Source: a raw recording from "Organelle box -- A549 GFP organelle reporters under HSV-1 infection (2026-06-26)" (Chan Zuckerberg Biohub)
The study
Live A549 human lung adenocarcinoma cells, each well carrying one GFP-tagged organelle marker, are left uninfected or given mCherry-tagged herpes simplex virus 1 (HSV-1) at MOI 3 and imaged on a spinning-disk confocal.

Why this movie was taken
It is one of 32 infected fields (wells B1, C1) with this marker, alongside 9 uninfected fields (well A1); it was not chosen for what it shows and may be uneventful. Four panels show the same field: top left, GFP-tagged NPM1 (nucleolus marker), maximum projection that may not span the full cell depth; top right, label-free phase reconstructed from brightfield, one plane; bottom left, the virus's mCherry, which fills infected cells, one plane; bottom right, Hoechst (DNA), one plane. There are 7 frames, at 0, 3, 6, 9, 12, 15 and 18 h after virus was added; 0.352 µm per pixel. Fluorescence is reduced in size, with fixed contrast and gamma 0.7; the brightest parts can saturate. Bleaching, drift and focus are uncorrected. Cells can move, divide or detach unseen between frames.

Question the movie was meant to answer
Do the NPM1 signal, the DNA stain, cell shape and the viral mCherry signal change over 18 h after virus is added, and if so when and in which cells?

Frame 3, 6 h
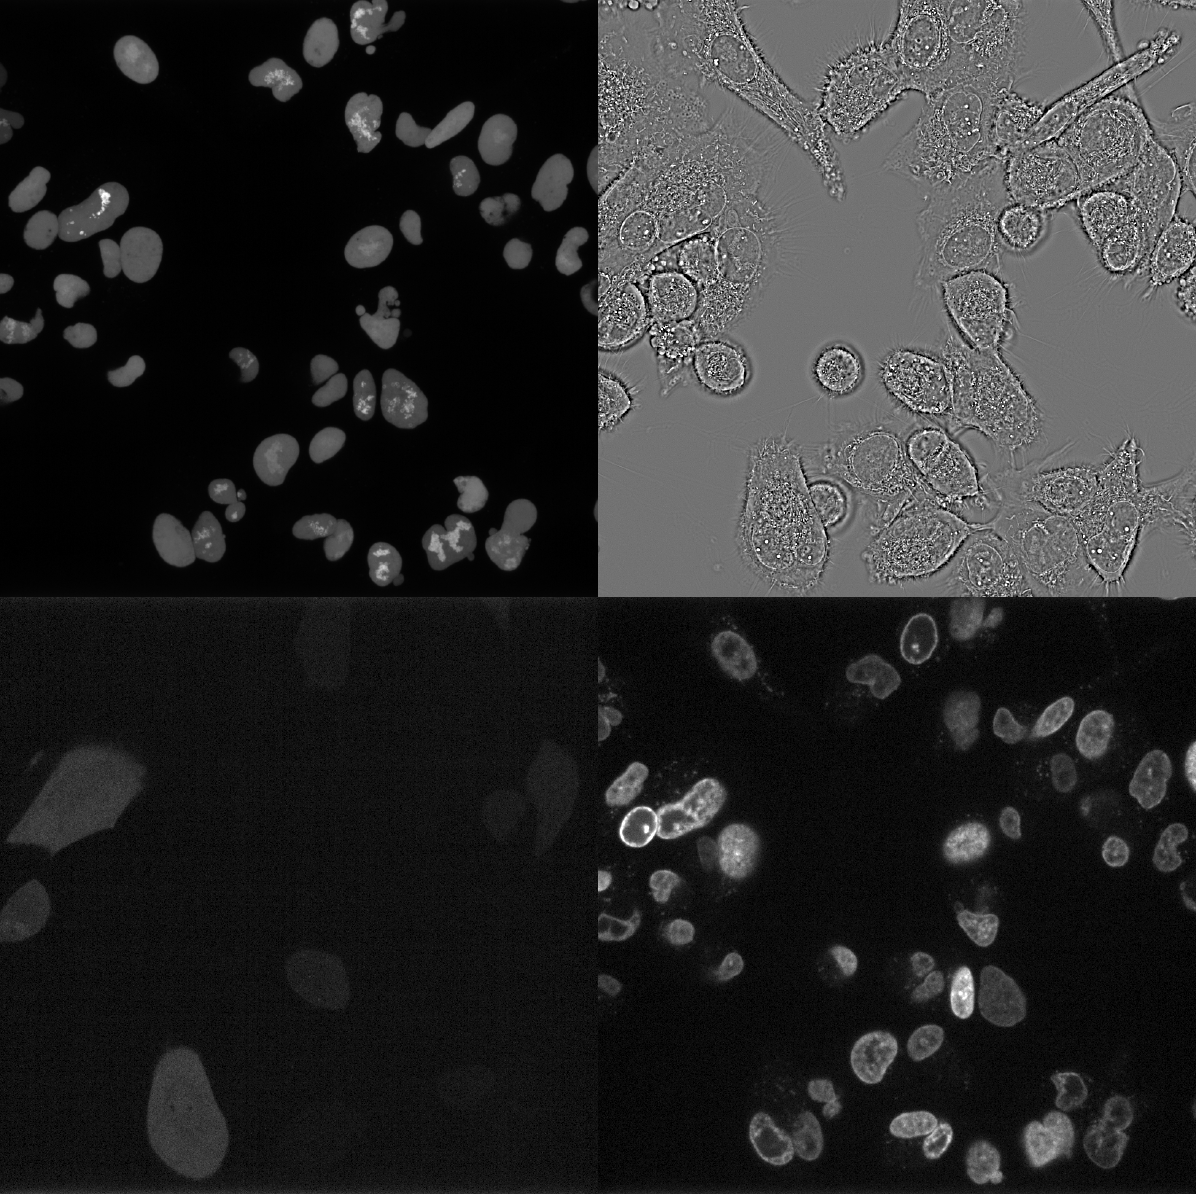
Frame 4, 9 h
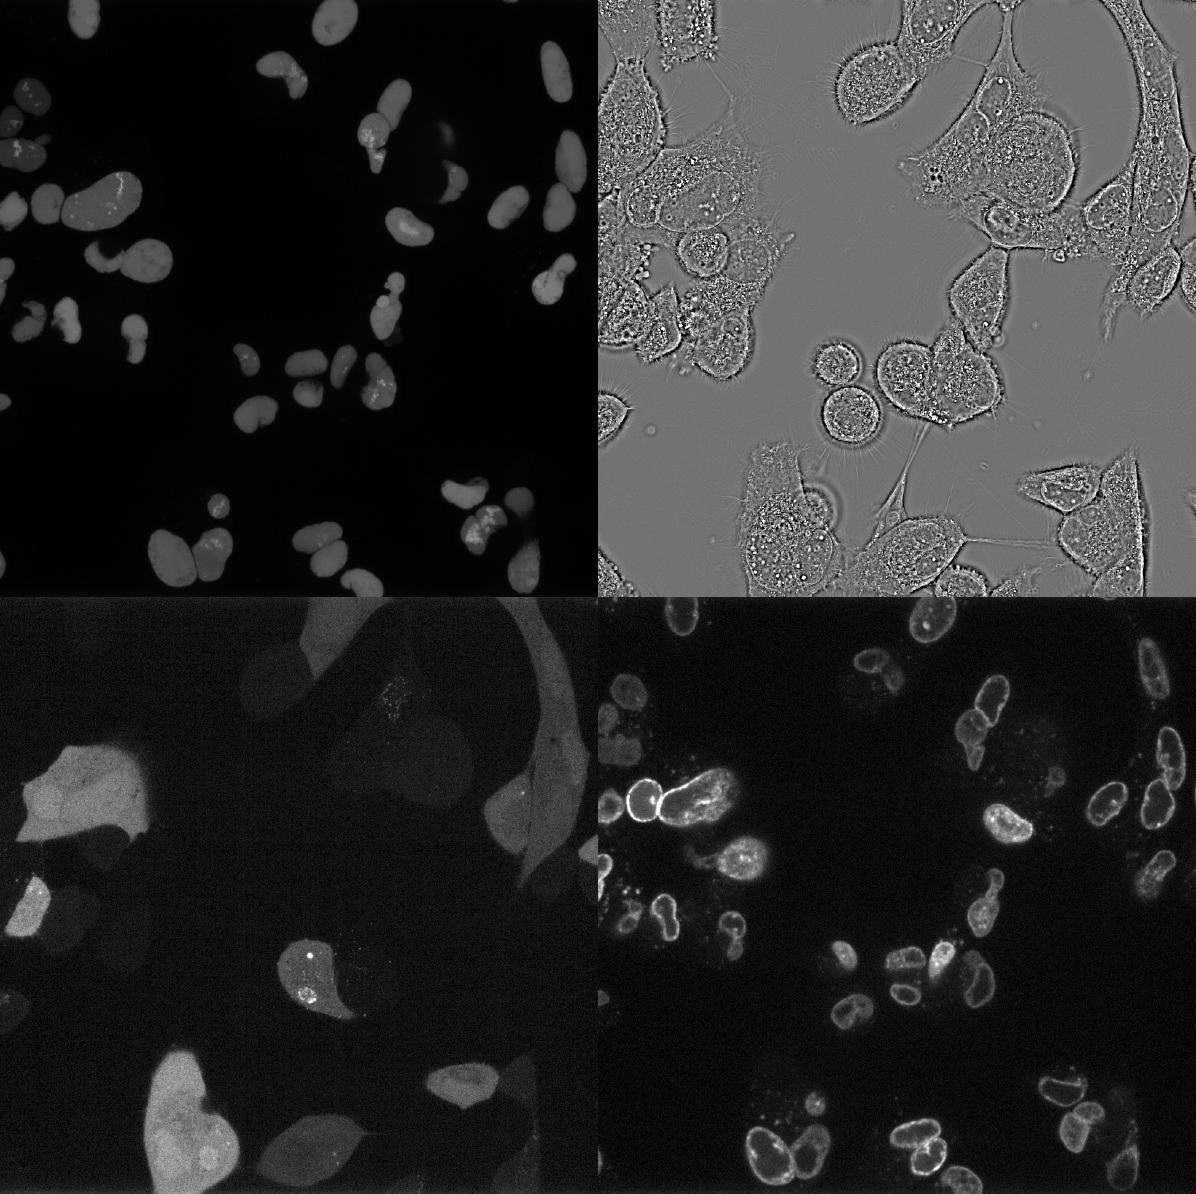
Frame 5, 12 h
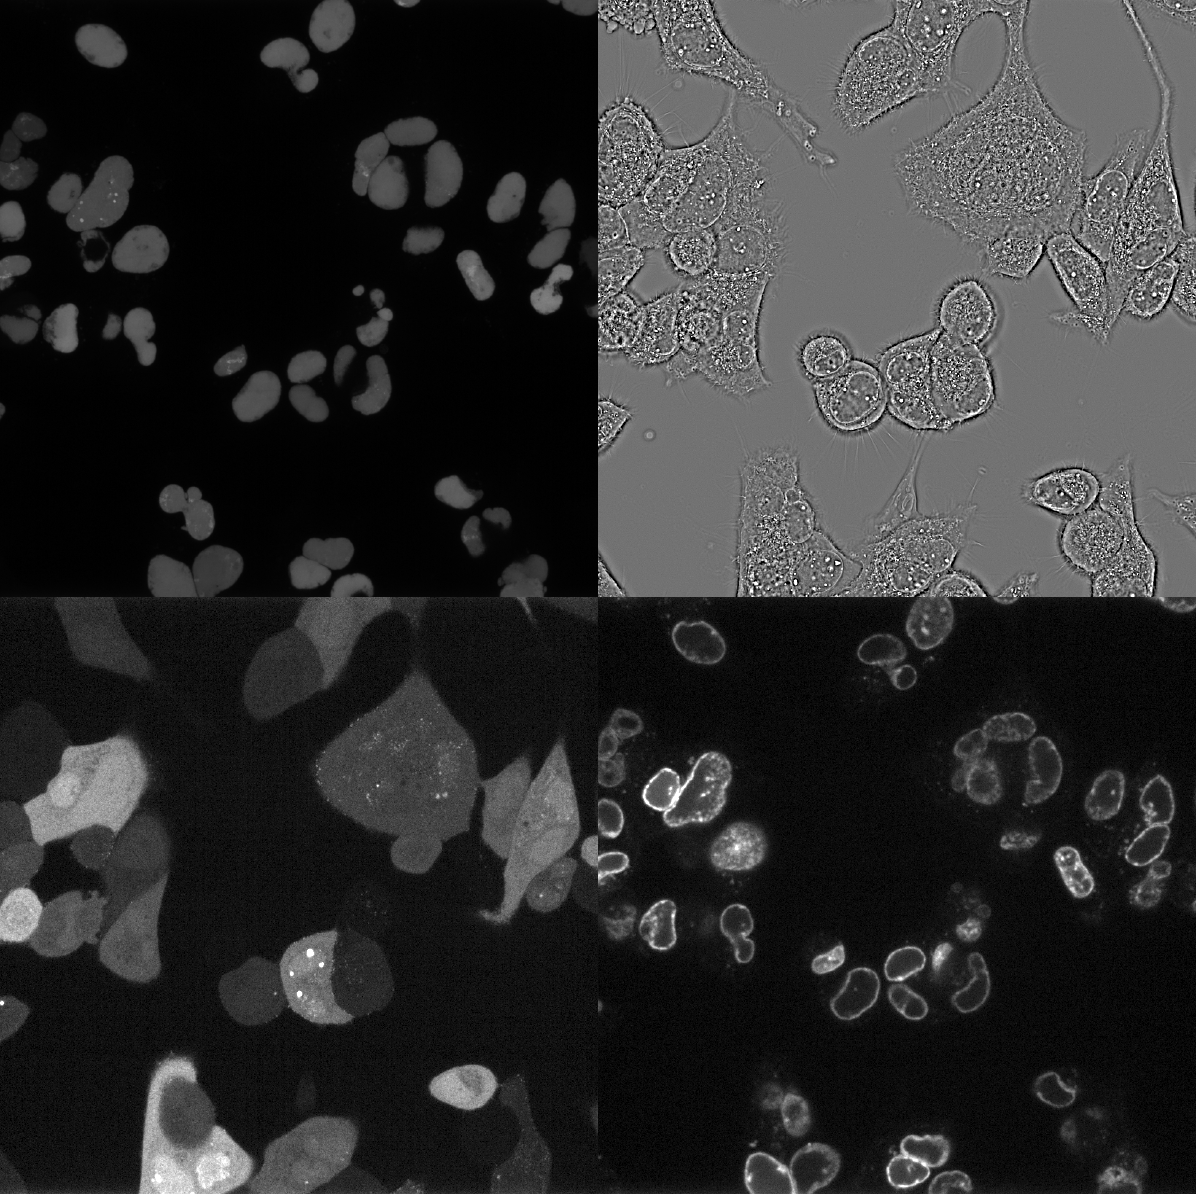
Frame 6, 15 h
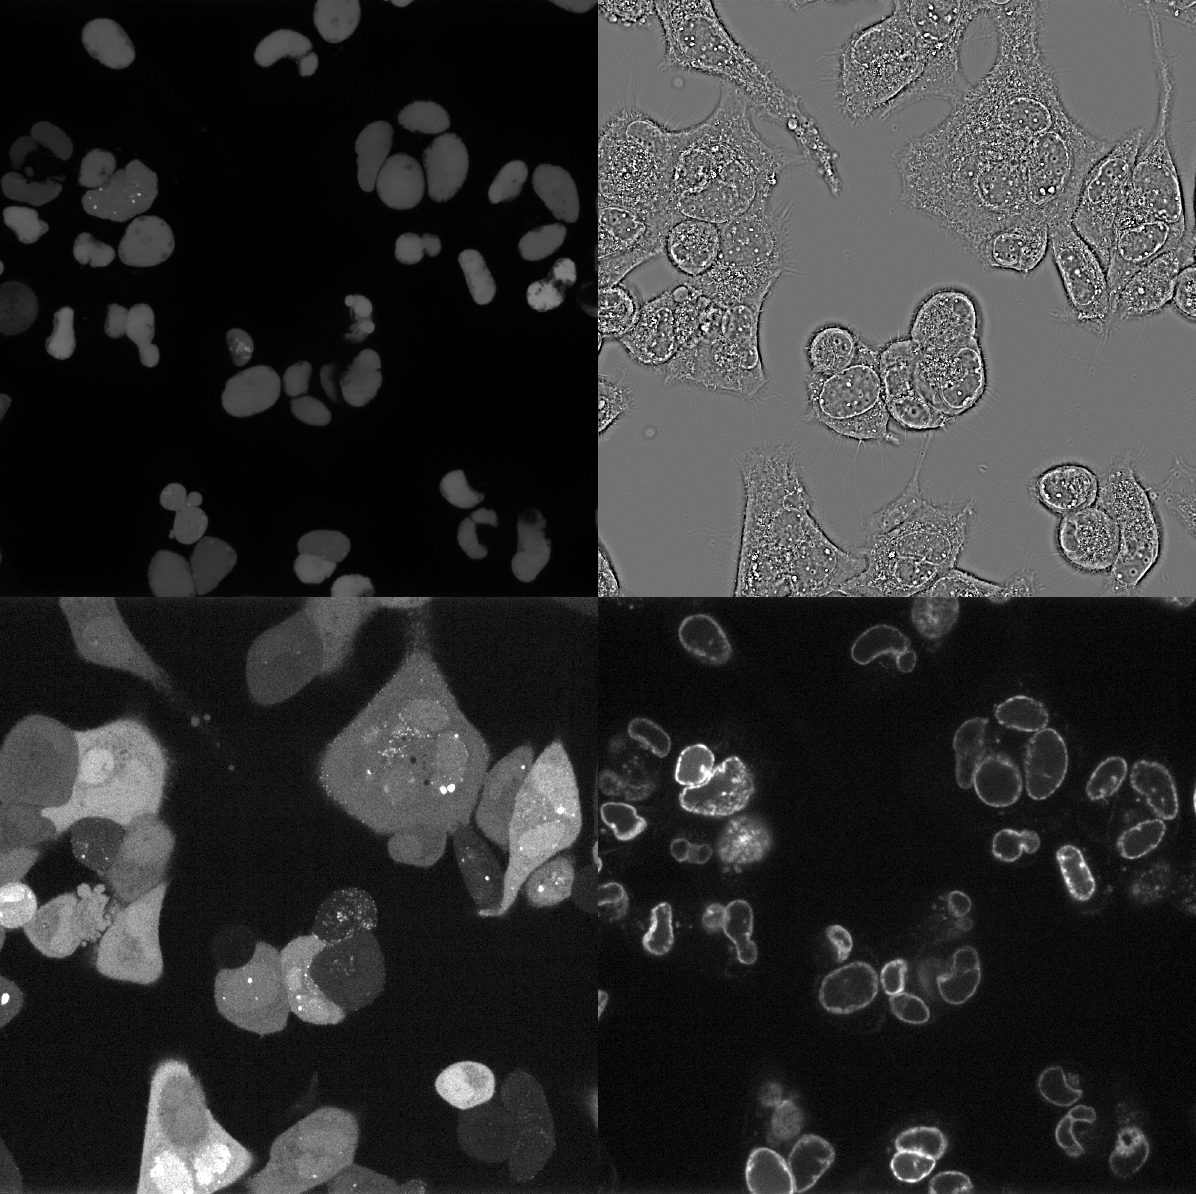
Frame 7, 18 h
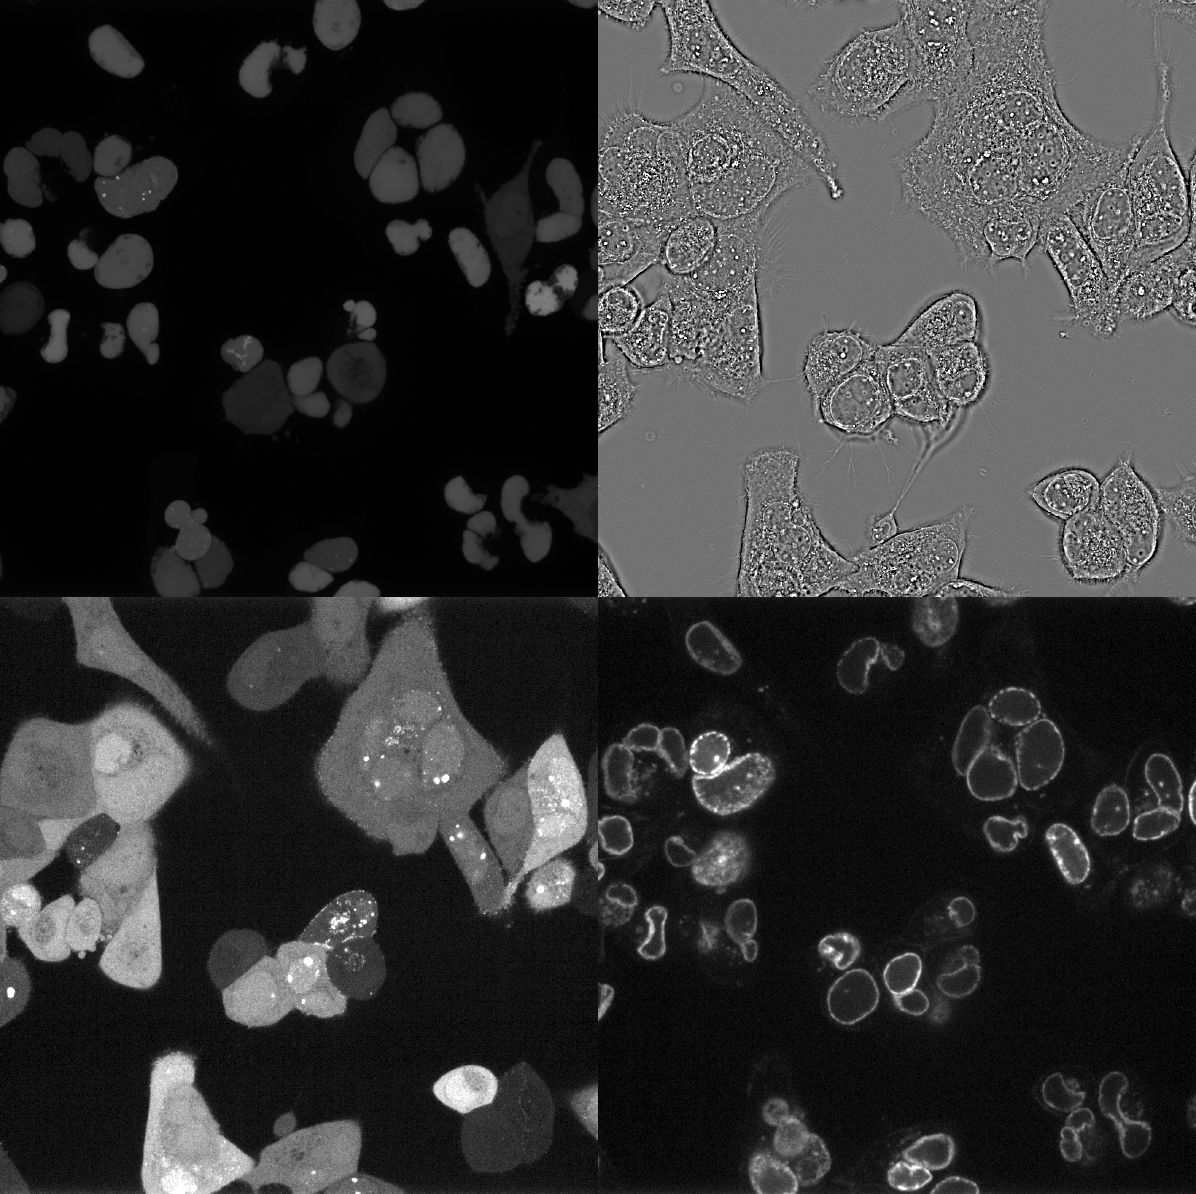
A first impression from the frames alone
NPM1 spreads through whole cells while a Hoechst rim persists, and this does not track mCherry level. Seen: NPM1 drops over the nucleus and fills the cell outline in one cell at 15 h and several by 18 h. Hoechst still draws a nuclear rim, and one affected cell stays weakly mCherry-positive while brighter cells keep NPM1 nuclear. Known: HSV-1 disperses nucleolar proteins and can dilate nuclear pores or impair the envelope; mitosis would also release NPM1, but chromatin would condense. Inference: this looks like a second, cell-by-cell step after nucleolar dispersal, in which nuclear containment of NPM1 is lost by leakage or by altered import and export. Three-hour sampling cannot show whether it is abrupt.

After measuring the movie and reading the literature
Late-infected cells spill a nuclear protein cell-wide
Late in herpes infection a minority of cells (10 clear cases in three fields at 18 h) have the nuclear protein NPM1 spread through the whole cell while the outline of nuclear DNA is still there; why it leaves the nucleus was not tested.

What is untested comes first. Nothing here distinguishes leakage from altered NPM1 transport or an early death step: no inert nuclear reporter, envelope marker or viability dye was filmed, and mCherry already occupied both compartments.

NPM1 normally sits in nucleoli, and HSV-1 is known to disperse it. In this infection a minority of cells go further. At 18 h, 10 cells in three fields have NPM1 throughout the cell and a visible Hoechst rim: 4 in the main movie, 5 in field_B_1_4 and 1 in field_C_1_9. About 141 nuclei were segmented in the four infected fields. Another 3-5 whole-cell signals, including those in field_C_1_2, lack a clear rim. Nine of the ten clear cases come from well B1, so repetition in a second well is thin.

In 5 of 5 cells measured before and after, nuclear NPM1 fell 2.6-4.5-fold and cytoplasmic NPM1 rose from 1-2 to 20-68 between consecutive frames. Four ended at a cytoplasm/nucleus ratio of 0.77-1.12, one at 0.40. A sixth was caught with only partial loss, ratio 0.10. Equalisation is therefore common but not universal, and three-hour sampling cannot show a switch. In the polygonal cell 86% of projected NPM1 and 93% of mCherry remained: redistribution, not simple loss, in that cell.

Two uninfected movies contain whole-cell NPM1 too, but with condensed chromosomes or bright newly divided nuclei; one rimless fragment is an exception. The rim-bearing state was seen in 0 of 2.

The mCherry statement holds within its limits: ten affected cells rank from 0.00 to 1.00 among unaffected nuclei. Only a strong dependence is excluded, and mCherry is a single plane.

Could the maximum projection create this? It can raise apparent cytoplasm above or below a nucleus, hide nuclear exclusion and distort totals and ratios, so exact C/N values and the 86% are soft. It cannot make cytoplasm beside the nucleus rise from about 1 to 40-68 while the in-plane nucleus dims and its neighbours stay unchanged. Overlapping cells spoiled two cells' ratios, which are not used.

The best reading is barrier failure (about 50%), with death and altered transport both open; several cells round or retract. The nearest opened paper, PMC6584977, shows dilated pores at 12-16 h in fixed cells. New, as far as I found, is only the live single-cell NPM1 step. The pore-gating paper was unavailable and searches ran out.

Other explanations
1. Altered NPM1 import or export across an intact barrier, about 22%. For: NPM1 shuttles; some nuclei look darker than cytoplasm; partial cases exist. Against: 4 of 5 cells end near equality instead of nuclear emptying. Not excluded.
2. An early step of cell death as the sole account, about 23%. For: rounding, retraction or small surface blebs in several cells. Against: nuclear mCherry not lost in 5 of 5 before/after cells, no condensed chromatin in the 10 rim-bearing cells, left-edge cell unchanged in type over 3 h. Not excluded; overlaps the best explanation.
3. Mitosis or recent exit, about 3% for rim-bearing cells: controls show condensed chromosomes or bright reforming nuclei. It could account for some of the 3-5 rimless signals.
4. Bleed-through, bleaching, overlap, projection or focus, about 2%. Bright-mCherry pixels lack GFP, neighbours in the same frame stay nuclear, and the new signal follows the cell outline.

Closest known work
Nearest opened: PMC6584977 (Wild et al. 2019). Fixed HSV-1-infected Vero cells; electron microscopy shows pores dilated at 12-16 h with nuclear material protruding, promoted by Us3. Same: late timing and a plausible route. Different: no live cells, no NPM1, no whole-cell redistribution followed in single cells. What is left as new is only the observation that NPM1 moves from nucleus to whole cell in individual living cells, after nucleolar dispersal and with a DNA rim still visible.
PMC3019417 (opened; abstract): UL24 redistributes B23/NPM1; no later whole-cell step described.
PMC10535440 (opened, a check, passages): cites UL24-driven B23 dispersal, including a 2011 Virology paper on B23 and nuclear egress that I did not read and that could contain cytoplasmic B23.
PMC8706699 (opened, a check, passages): review favouring envelopment/de-envelopment over impaired pores.
PMC8673650 (opened, a check, passages): only its citation of envelope breakdown (Klupp 2011) was found.
PMC2519620 (Hofemeister & O'Hare 2008, nuclear pore composition and gating in HSV-infected cells): directly relevant, could not be opened.
PMC7575006 (search abstract only): circovirus infection moves NPM1 to nucleoplasm and cytoplasm.

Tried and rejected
Automated C/N ring measure: gave 0 whole-cell cells in the main movie although several are visible (spindle 0.37, just under threshold; others sampled background). It failed its positive control, so neither its zeros nor its positives are used; only its nucleus count and mCherry values are. Replaced by thresholded candidates judged by eye, not blind.
Misplaced or mixed discs in a check, ratios not used: main lower-left cytoplasm at 15 and 18 h; right-central cytoplasm before the change lies in dim mCherry (16.8), probably outside the cell in the mCherry plane, so its 'before' value rests also on the images; polygon cytoplasm at 15 h likewise (mCherry 67); C_1_9 round at 18 h; B_1_4 'top' and 'cone', where neighbours overlap (top printed C/N 1.30 and 2.53).
The printed rank mean 0.52 and p = 0.97 include a point that missed its cell; not used.
mCherry N/C as a leak probe: uninformative. Rim continuity was judged in one plane, so gaps cannot be excluded. Identity of the B_1_4 spindle cell at 18 h (then round) is inferred. Checks were script errors.

